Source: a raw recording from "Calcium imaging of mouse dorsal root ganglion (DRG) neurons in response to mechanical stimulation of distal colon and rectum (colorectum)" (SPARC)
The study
The authors keep DRGs connected to the colorectum ex vivo, stimulate the colorectum mechanically (distension, mucosal shear) and then chemically, and record which ganglion neurons respond and where they lie.

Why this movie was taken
It is one of many recordings made across ganglia, mice and stimuli, and was not chosen for what it shows. T13 ganglion, male mouse, 23.8 weeks, saline group. VGLUT2 sensory neurons express GCaMP6f (brighter when calcium rises); widefield. Only a small share of a ganglion's neurons serve the colon. Stimulus, read from the file name: fluid flow along the colorectal lining; onset times not recorded. Top: fluorescence, reduced in size. Bottom: same field, aligned, each spot's rise over its baseline relative to its surroundings (black none, white 4%), lightly smoothed in space and time; it hides changes shared by the whole field. Focus shifts, movement or debris can light it up; rings or crescents are probably dust on the optics. 175 frames, 0 to 34.8 s, one in 12 of 2100 kept, so brief events can be missed. Scale not recorded; the record's pixel size and frame rate do not fit this file.

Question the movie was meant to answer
Do any neurons in this ganglion change calcium during mucosal shear, and if so which, where and when?

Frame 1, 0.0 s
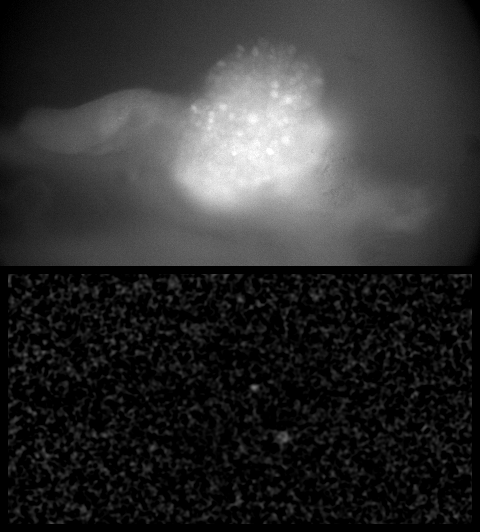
This is a dorsal root ganglion still wired to the colorectum: a mound of sensory cell bodies, with tapering tissue on either side that is probably nerve or root. Each neuron has one axon that splits, one branch running to a peripheral target and the other to the spinal cord. In colonic afferents, force on the gut wall opens mechanosensitive channels in the endings, and spikes travel toward the cord. Spikes that invade the soma open voltage-gated calcium channels, and GCaMP6f brightens. The soma therefore reports what its distant ending felt, with calcium outlasting each spike. Fluid shear over the mucosa should recruit only the few neurons with suitable endings there.

At the start, most of the ganglion is quiet relative to baseline. Many round somata stand out at the upper edge and across the middle, but resting brightness reflects indicator level and focus as well as calcium, so bright cells need not be active. Two places sit slightly above baseline: a compact spot matching a bright mid-ganglion soma, and a broader, fainter patch in the hazy lower part, perhaps a deeper, defocused neuron. They could be ongoing activity, calcium decaying from earlier firing, or slight focus change. With flow onset unknown, neither can yet be called a shear response.

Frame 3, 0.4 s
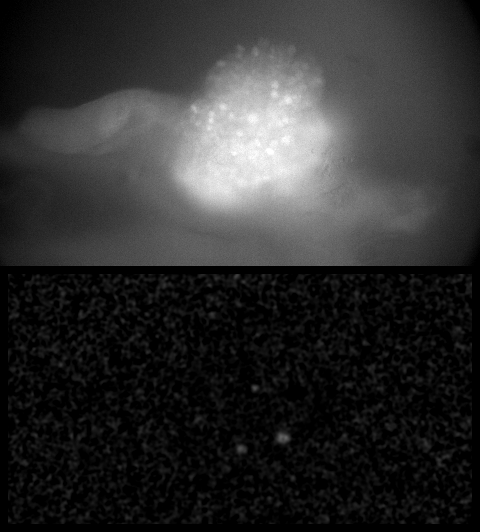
A second neuron in the hazy lower ganglion is probably loading calcium. A soma-sized spot, toward the nerve-like tissue on the left side of the earlier patch, is not distinguishable at first, is faint by 0.2 s and is clearer now. A rise over a few tenths of a second suits a short run of spikes invading the soma, with GCaMP6f summing the calcium each one admits. The earlier patch holds its level and only looks more compact as the grain settles, so that cell is neither loading nor clearing much calcium yet. The mid-ganglion soma, in contrast, dims from about 1.6% to 0.9%, so its calcium is probably draining after spikes fired before the recording began.

These differing courses argue against one focus shift across the ganglion. All the changes are only about a percent or so, and smoothing is least reliable at the recording's start. Two neighbouring cells raised together could share a stimulus, but without a flow onset, spontaneous firing remains equally possible.

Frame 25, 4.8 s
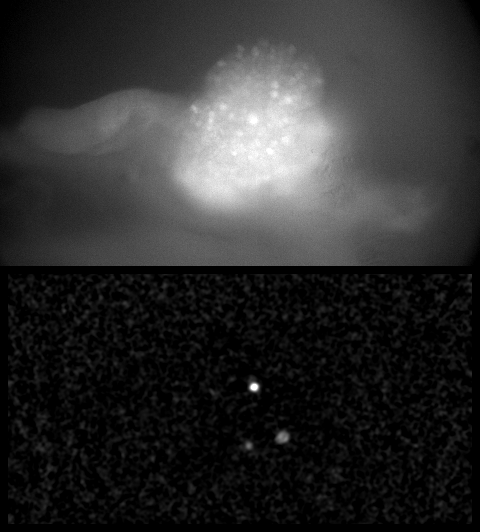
The mid-ganglion neuron is firing in separate bouts. Its early glow is gone by 1.2 s, so it was probably calcium left from earlier spikes. Calcium then climbs from about 2.2 s to just under the 4% ceiling at 2.8 to 3.0 s, falls by 4.2 s, and jumps to the ceiling by 4.8 s, when the soma also stands out in plain fluorescence. Such steep rises probably reflect bursts whose spikes admit calcium faster than pumps and buffers can clear it. The ceiling hides how much larger the second burst is.

The larger lower neuron follows its own course, fading until 2.6 s and then reloading gradually. The smaller lower spot also fades, but signal returns about half a soma-width or more closer to the larger one; since the other cells hold position, this is probably an adjacent, overlapping neuron.

These separate rhythms argue against a shared focus shift. The burst near 4.4 to 4.8 s coincides with a first slight displacement of the tissue at about 4.6 s, so it could mark the start of flow. This cell was already bursting two seconds earlier, however, so ongoing firing remains possible.

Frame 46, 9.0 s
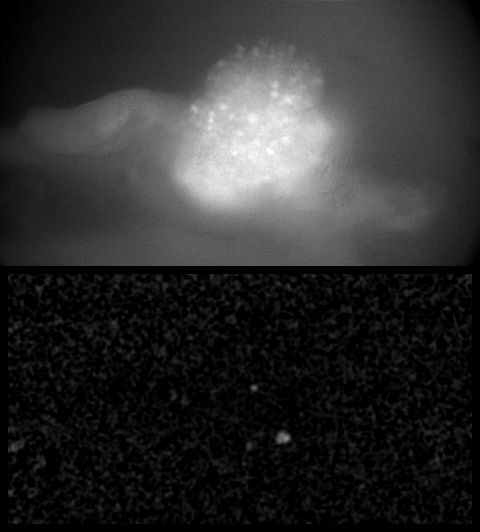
The mid-ganglion neuron is clearing the calcium from its large burst. Its soma stays at or near the 4% ceiling until about 7.0 s, drops through 7.6 s, and is only faintly raised by 9.0 s. In plain fluorescence the soma's unsaturated rim peaks near 5.0 s, then holds a lower level for about two seconds, so spikes probably kept arriving before pumps and mitochondria removed the load.

From about 5.2 s the whole preparation trembles slightly, about once a second as sampled. Pumped fluid reaching the gut could do this, so flow may begin here, but nothing in the recording names the cause. Around then two more neurons probably take up a little calcium. One, in the ganglion's right half level with the mid-ganglion soma, is faintly raised from about 5.6 to 7.8 s. Another, well to the left of that soma, is weakly raised from about 5 s and flashes at 7.6 s before fading within half a second. Both are soma-sized and stay put, unlike tremor at an edge.

The larger lower neuron holds steadily near 2%, suggesting continuing calcium entry. The smaller lower signal becomes two-lobed at 6.8 s, is weighted toward its original side at 7.6 s, then fades, which supports two adjacent neurons active at different times. A shear response, if present, involves few cells.

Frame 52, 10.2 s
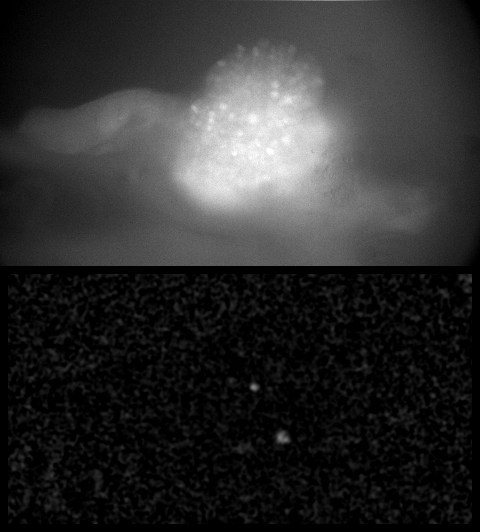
The mid-ganglion neuron is probably firing again, this time in a much smaller bout. Its calcium stays low until about 9.4 s, climbs by 9.8 s and begins to slip by 10.2 s, well short of the 4% ceiling. A rise interrupting a decline that had nearly finished needs fresh calcium entry, which fits this cell's earlier pattern of repeated bouts.

Another neuron, in the upper ganglion between that soma and the upper edge, probably fired a spike or a few. Its soma-sized spot appears at 9.2 s, is clearest around 9.4 to 9.6 s, and has gone by 10.2 s. This faint, one-second transient starts before the mid-ganglion rise and fades as that cell peaks, so a shared focus shift is unlikely. Both could be sensing the same flow, but one near-coincidence cannot show that.

The larger lower neuron remains raised without a clear new rise, while the smaller lower signal fades to a diffuse haze.

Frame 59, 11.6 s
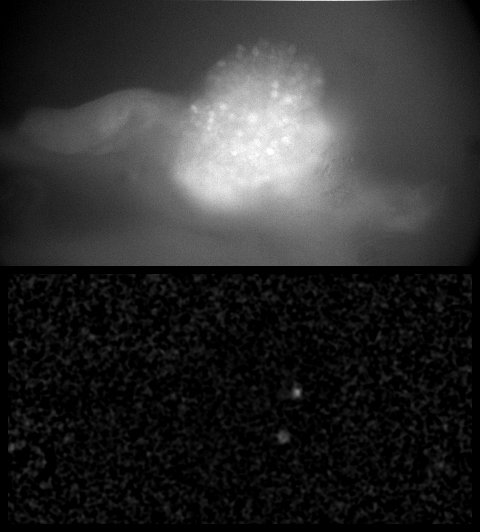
The neuron in the right half of the ganglion, level with the mid-ganglion soma, is now loading calcium in earnest after its weak earlier rise. Its compact, soma-sized signal is just detectable at 10.8 s, clear by 11.2 s and still strengthening at 11.6 s. A climb over most of a second suggests several spikes invading the soma, each adding calcium before the last is cleared, rather than one isolated spike.

The mid-ganglion neuron meanwhile dims steadily and is lost in the background by 11.6 s. This small bout clears much faster than the earlier large burst, which suggests that the burst's long plateau came from a heavier calcium load, continued spikes, or both.

The larger lower neuron holds until about 10.8 s, then falls modestly, so calcium removal probably now outpaces entry. The smaller lower signal fades out.

One cell rising as others fall argues against a shared focus shift. Such staggered activity could be endings meeting the flow at different moments, or independent spontaneous firing.

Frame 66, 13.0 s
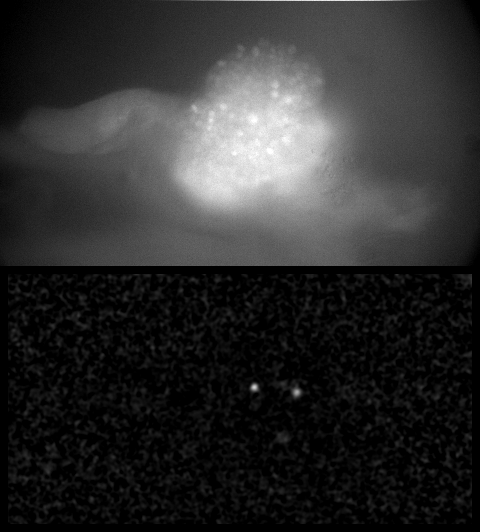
The mid-ganglion neuron has begun another bout. Its calcium was indistinguishable from background until about 12.6 s, is faintly up at 12.8 s and strong by 13.0 s, already higher than in the small bout near 9.8 s. Such a steep climb, over a few tenths of a second, probably reflects several closely spaced spikes invading the soma. Its bouts come at irregular gaps of roughly two to five seconds, which looks more like intermittent bursting than one response locked to flow onset, although uneven or pulsing flow could also produce it.

The right-side neuron stays raised throughout with little further climb. Having held for over a second, it is probably still firing, with calcium entry roughly matching removal.

The larger lower neuron keeps fading and is only a faint haze by 13.0 s, so its input has probably slowed or stopped. That reversal in one cell while another holds and a third surges again favours separate activity over a shared focus shift.

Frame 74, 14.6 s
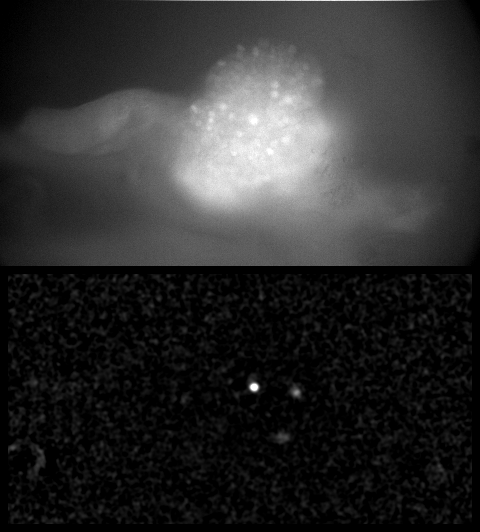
The mid-ganglion neuron is firing a second, stronger burst on top of the bout that began near 12.8 s. Its calcium peaks around 13.0 to 13.2 s, sags by 13.6 s, then climbs from 13.8 s to the 4% ceiling by about 14.4 s, where it remains. The sag probably marks a brief pause in spiking. The next spikes then arrived before the first calcium load was cleared, so the two summed, though a higher firing rate would give the same steep climb. This is the cell's second ceiling-level response, about ten seconds after the first.

The right-side neuron holds until about 13.6 s, then declines modestly, so its firing has probably slowed. The larger lower neuron strengthens slightly from 13.8 s, reversing its fade, and by 14.6 s the haze spreads toward its smaller neighbour. Slight sample movement could contribute to that diffuse change, but hardly to the mid-ganglion cell's sustained climb. Recruitment remains sparse, and these cells still do not rise together.

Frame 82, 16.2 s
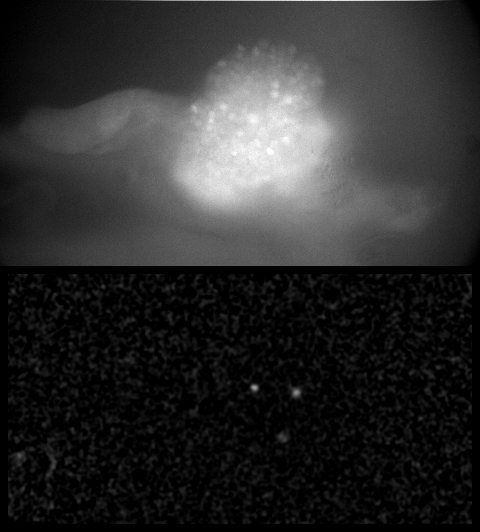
The mid-ganglion neuron is clearing calcium again, so its second large burst has probably ended or slowed sharply. The soma stays at the 4% ceiling through about 14.8 s, shrinks at its edges by 15.2 s, and is well below the ceiling by 16.0 to 16.2 s. It held the ceiling for only about a second, whereas the first large burst held at or near it for roughly two. In plain fluorescence its unsaturated rim also brightens less than in the first burst. Fewer spikes, ending sooner, would explain both.

The right-side neuron wavers until about 15.4 s, then recovers modestly and looks rounder by 16.0 s. That suggests renewed spiking, although its changing outline allows for slight movement or an overlapping neighbour. The larger lower neuron strengthens until about 15.4 s, then fades. The haze toward its smaller neighbour has gone, so it gives no firm sign of that cell firing again.

The same three neurons stay active on separate courses, with no clear new recruitment.

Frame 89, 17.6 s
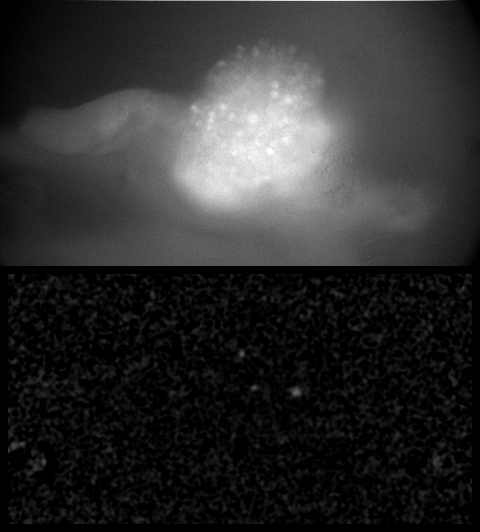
A neuron in the upper ganglion, between the mid-ganglion soma and the upper edge, has probably just fired. Its compact, soma-sized signal is barely detectable at 17.4 s and clear, though still weak, by 17.6 s, which suggests only one or a few spikes so far. It occupies the same spot as the cell that flashed near 9.4 s. It is therefore probably the same neuron, sparsely active and firing again after about eight seconds, rather than one newly recruited by flow.

The mid-ganglion neuron keeps clearing its second large burst and is only faintly raised from about 17.2 s. The larger lower neuron sinks almost to background, so its calcium entry has probably slowed or stopped. The right-side neuron stays raised without a clear climb, now for over six seconds, consistent with continued firing; its slightly broader outline still allows for movement or an overlapping neighbour.

Activity is passing among a few cells, with no shared rise that would identify shear.

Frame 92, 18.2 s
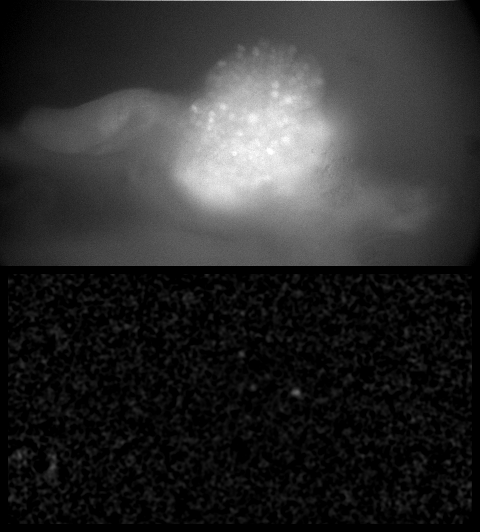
The upper-ganglion neuron is already clearing its calcium, so it probably fired only one or a few spikes. Its signal is strongest around 17.6 to 17.8 s and weaker, though still visible, by 18.2 s. This small, brief rise matches the one near 9.4 s in size, length and place, which fits one sparsely firing cell.

The mid-ganglion neuron sinks close to background with no new climb, finishing recovery from its second large burst about three seconds after leaving the ceiling. That slow tail suggests residual calcium still being removed, although occasional spikes could prolong it. The right-side neuron holds steady and is now the most raised cell; holding while the other two decline, it probably still receives spikes that offset its own clearance. The larger lower neuron remains indistinguishable from background.

No further neuron joins clearly, so the ganglion is in a relative lull, although the slight tremor of the preparation continues.

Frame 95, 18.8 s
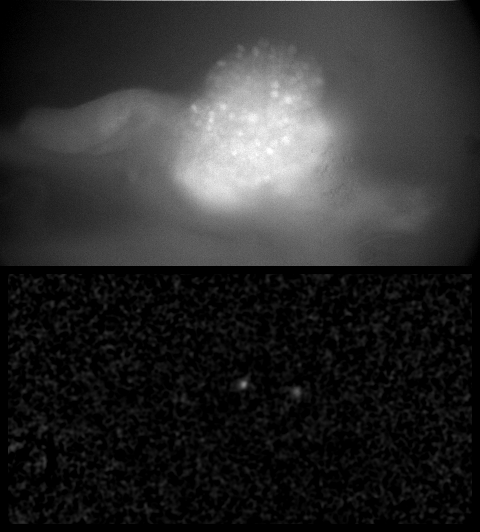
A neuron immediately beside the mid-ganglion soma, on the side toward the left-hand nerve-like tissue, is now loading calcium. Its signal is absent or barely hinted at 18.2 s, present at 18.4 s and still strengthening at 18.8 s. A build-up over about half a second suggests several spikes invading its soma rather than one. At 18.4 s it is visible alongside the fading mid-ganglion neuron, about one soma-width away, while the right-side neuron holds its place. It is therefore probably a separate cell, not the mid-ganglion neuron starting another bout or shifting position.

The mid-ganglion neuron sinks into background, and the upper-ganglion neuron is lost by about 18.6 s, after a transient of about one second that again fits only a spike or a few. The right-side neuron dims modestly, so its spiking has probably slowed.

One recruit as its neighbours fall quiet ends the lull but looks like further staggered firing. It could be an ending newly meeting the flow, yet a single cell cannot mark shear onset.

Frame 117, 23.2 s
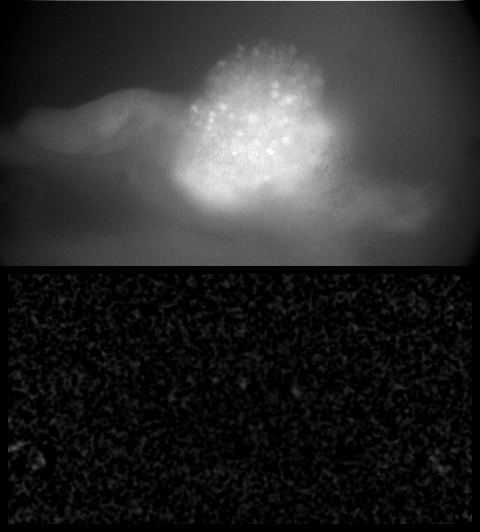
The neuron beside the mid-ganglion soma has probably sustained its firing for about four seconds and then stopped or slowed sharply. Its calcium peaks near 19.2 s at about 2%, slips by about a third by 21.8 s, recovers briefly at 22.2 to 22.4 s, then falls to a faint trace by 23.2 s. A sloping plateau this long suggests repeated but thinning spikes replacing calcium as pumps remove it, and the final drop within about 0.8 s suggests that supply failed. Its fixed position, with the mid-ganglion neuron still silent, strengthens the reading of a separate cell.

The right-side neuron falls by about 20.4 s to a faint residual level, which persists to 23.2 s. Its strong period is over, but the remainder, fixed in the same place, may be slow clearance or occasional spikes.

The mid-ganglion neuron shows no new bout, its longest pause so far. With the larger lower neuron also silent, the ganglion is nearly quiet even though the preparation still trembles. If that tremor is the flow, most of the cells active earlier no longer answer it.

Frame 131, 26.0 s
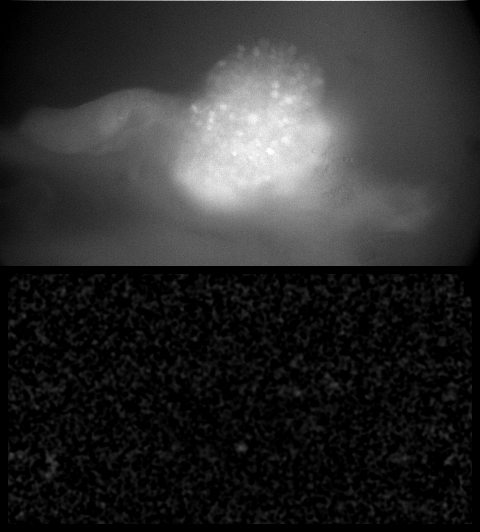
The ganglion falls almost silent, and then one neuron in its hazy lower part probably fires a short run of spikes. Its compact, soma-sized signal is absent at 25.0 s, clear by 25.6 s and no stronger at 26.0 s. Calcium entry was therefore brief, or has already slowed to match removal. It lies at the original site of the smaller lower neuron, so this is probably that cell resuming after a long silence rather than a new recruit.

The neuron beside the mid-ganglion soma loses its last trace by about 24 s, so its firing has not resumed. The mid-ganglion neuron itself remains quiet. The right-side neuron's faint residue almost vanishes near 25.0 s and returns at 26.0 s in the same place, perhaps with a few spikes, while a second faint patch appears farther out at the ganglion's edge. Both are too weak to call firing yet.

One small response after about two seconds of near silence does not look like flow driving a group of cells. If shear was on throughout, the quiet could reflect adapting endings, but spontaneous firing that has lapsed would look the same.

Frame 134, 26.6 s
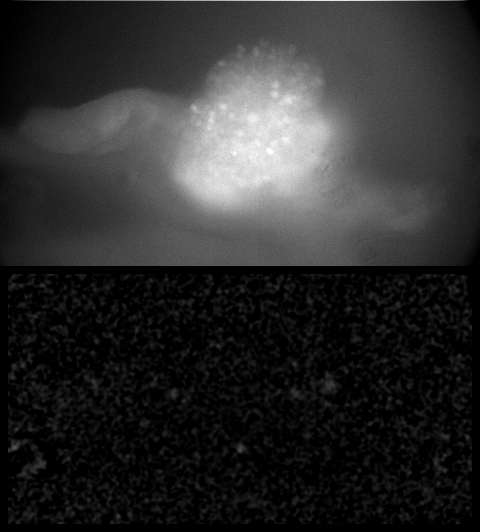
A patch at the ganglion's right edge, about three soma-widths outward from the right-side neuron, is probably a deeper, defocused neuron gaining calcium. It is hardly visible before 26.0 s, clear by 26.4 s and broader than an in-focus soma by 26.6 s. It stays clear at 26.4 s while the dust rings fade almost away, and it brightens as a rounded patch with no matching dark side, so tissue displacement explains it poorly. Its breadth means a local focus change cannot be excluded.

The right-side neuron itself is faintly raised in its usual place, so it may be receiving a few spikes again. The lower neuron holds steady with little further climb or fall, now for about a second. Either a few continuing spikes are balancing clearance, or a small calcium load is leaving slowly. A trace also flickers over the mid-ganglion soma near 26.0 to 26.2 s, too faint and brief to call a new bout. The spot at the left margin lies where the ganglion's border flickers in time with the tremor, so it is probably movement.

Activity is returning weakly after the lull, but a few cells restarting at different moments does not establish a response to shear.

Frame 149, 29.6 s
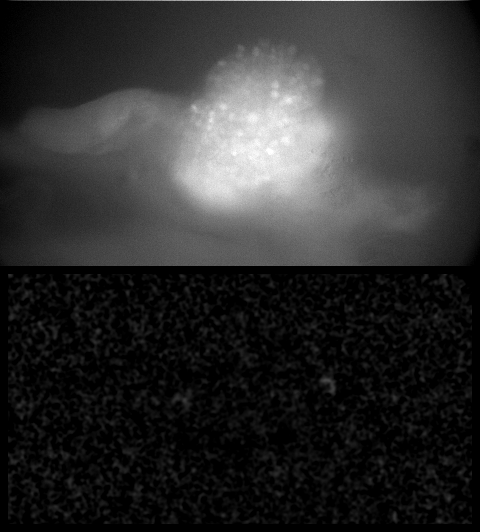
The neuron at the smaller lower site probably fires a second short run. Its signal fades most of the way to background by 27.2 s, returns compactly in the same place by 28.0 s, strengthens by 28.4 to 28.6 s and is gone by 29.2 s. This clearance in about half a second fits a small load of only a few spikes, and the repeat suggests intermittent firing by one cell. The upper-ganglion neuron probably fires again too: its spot returns at 28.6 to 29.0 s, in the same place as near 9.4 and 17.6 s and as briefly.

The right-side neuron stays faintly raised until about 29 s, so it is more likely a weakly active cell than noise. The preparation's tremor dies away by about 27.8 s, perhaps because the flow stops. The right-edge patch persists after it, so the tremor alone does not explain it. It looks like a thin crescent at 29.6 s, but its plain fluorescence hardly changes, so the shape is more likely grain than a shift. The left-margin haze at 29.6 s is too diffuse to call firing.

The mid-ganglion neuron stays silent. Two cells still firing about a second after the tremor fades show that this activity does not depend on it moment by moment.

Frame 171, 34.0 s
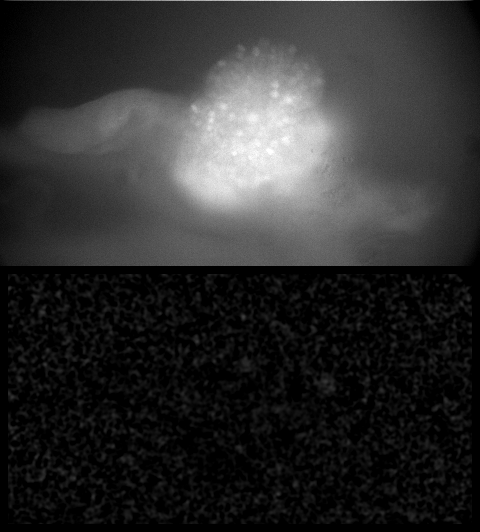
The right-edge patch is the only lasting signal, and probably a defocused neuron still receiving spikes at a low rate. It appears as a filled disc by about 30.4 to 31.0 s and is still visible at 34.0 s, with wavering but no firm decline; in plain fluorescence it stays about 2% above its earlier level. Calcium held for so long suggests entry roughly matching removal, although a lasting local focus change would look similar.

The right-side neuron, inward of it, loses its last faint signal by about 31 s and does not recover, so its weak firing has probably ended some three seconds after the tremor stopped.

A broad, faint patch between the upper neuron and the mid-ganglion soma shows at 32.6 s and again at 34.0 s, off the upper neuron's own site and too close to background to call firing. The left-margin haze fades away, and the mid-ganglion and lower neurons stay silent.

The ganglion is quieter than while the preparation trembled, which would suit a flow that has ended, but activity had already thinned well before the tremor stopped.

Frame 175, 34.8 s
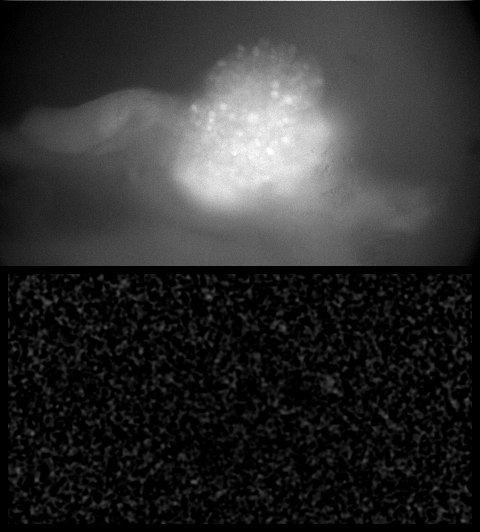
The right-edge patch, probably a defocused neuron still receiving occasional spikes, stays raised as the recording ends. Its signal firms slightly by 34.2 to 34.4 s and holds at 34.6 s, so calcium entry and removal are roughly balanced. It looks more ragged at 34.8 s, but grain rises everywhere then, probably because smoothing weakens at the recording's end, so this is not a fall in calcium.

The smaller lower site is faintly raised from about 34.2 s and may be starting to load calcium again, though it barely exceeds the grain. Another faint spot near the upper edge is no clearer. The mid-ganglion neuron stays silent.

Overall, a handful of neurons changed calcium, in staggered bouts strongest in the first half. That sparseness suits shear-sensitive endings, and several cells first became active around or after the time the preparation began to tremble, near 5 s. Others were already active before then, though, and no group rose together, so spontaneous firing remains possible.

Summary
Force on the colorectal lining can open channels in sensory endings. The resulting spikes travel toward the spinal cord, and those invading the ganglion soma admit calcium, which GCaMP6f reports. Here about eight neurons changed calcium at different times while most stayed quiet. The mid-ganglion neuron fired irregular bouts, one just under the 4% ceiling (2.8–3.0 s) and two reaching it (about 4.8–7.0 and 14.2–15.2 s), then fell silent but for a faint trace near 26 s. A larger lower neuron rose and fell slowly until about 17 s, beside two smaller overlapping sites. A right-side neuron was weakly raised at 5.6–7.8 s, strongly from 10.8 to 20 s, then faintly until about 31 s. A left-side neuron flashed at 7.6 s. An upper neuron flashed near 9.4, 17.6 and 28.8 s, always in the same place. A neuron beside the mid-ganglion soma held a sloping plateau at 18.8–22.4 s. A broad patch at the right edge, raised from about 26 s to the end, is probably a defocused neuron.

The preparation trembled slightly from about 5.2 to 27.8 s, roughly once a second as sampled. This may be the pumped flow.

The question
Partly answered. Neurons did change calcium: the mid-ganglion cell most clearly (4.8, 10.2 and 14.6 s), the larger lower neuron (0.0 and 10.2 s), the right-side neuron (11.6–19 s), the mid-ganglion cell's neighbour (18.8–22.4 s) and, more weakly, the upper (9.4, 17.6, 28.8 s), left (7.6 s) and smaller lower cells (0.4–2, 6.8 and 26.0 s). Compact, fixed signals with independent courses make a shared focus shift unlikely.

The movie does not prove that shear caused any of them. The tremor offers a possible flow period: an S1 shear recording from another mouse is displaced over nearly the same 6–28 s, although two other shear recordings of this ganglion show no sustained tremor. The right-side, left, upper and neighbouring cells became active only around or after its start, which suits shear. The mid-ganglion and lower cells were active before it, so at least that early firing probably has another cause. No group rose together.

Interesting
1. The mid-ganglion neuron burst irregularly, then showed no clear bout for almost 20 s. At the same site in a distension recording of this ganglion, it was quiet for ten seconds and then fired repeated bouts from about 11 to 24 s, so it probably serves the colon and senses wall force. In related work on lower ganglia, afferents answering both shear and distension form the muscular-mucosal class (PMC6513768). Its early bouts here could follow gut contractions or be spontaneous. Filming the gut with logged flow, then blocking conduction in the nerve from the colon, would separate these.

2. Its neighbour began a plateau at 18.4 s, just as it recovered. A signal at that site also rose in another shear recording, but no separate response was seen there under distension in the same plane, so it may be a mucosal ending. Cross-excitation through satellite glia is less likely: in other work such coupling grows with colonic inflammation (PMC4602093) and was absent in 3-month-old mice (PMC9916822), and this is a saline animal. Repeated trials and gap-junction blockers would test it.

3. Calcium time courses differed: about one second in the upper neuron, several seconds in the larger lower and right-side ones. Firing rate probably explains much of this; neuron type, calcium clearance or defocus could contribute. I am fairly sure of the difference, unsure of its source. Equal spike trains evoked from the nerve, full-rate imaging and later subtype staining would help.

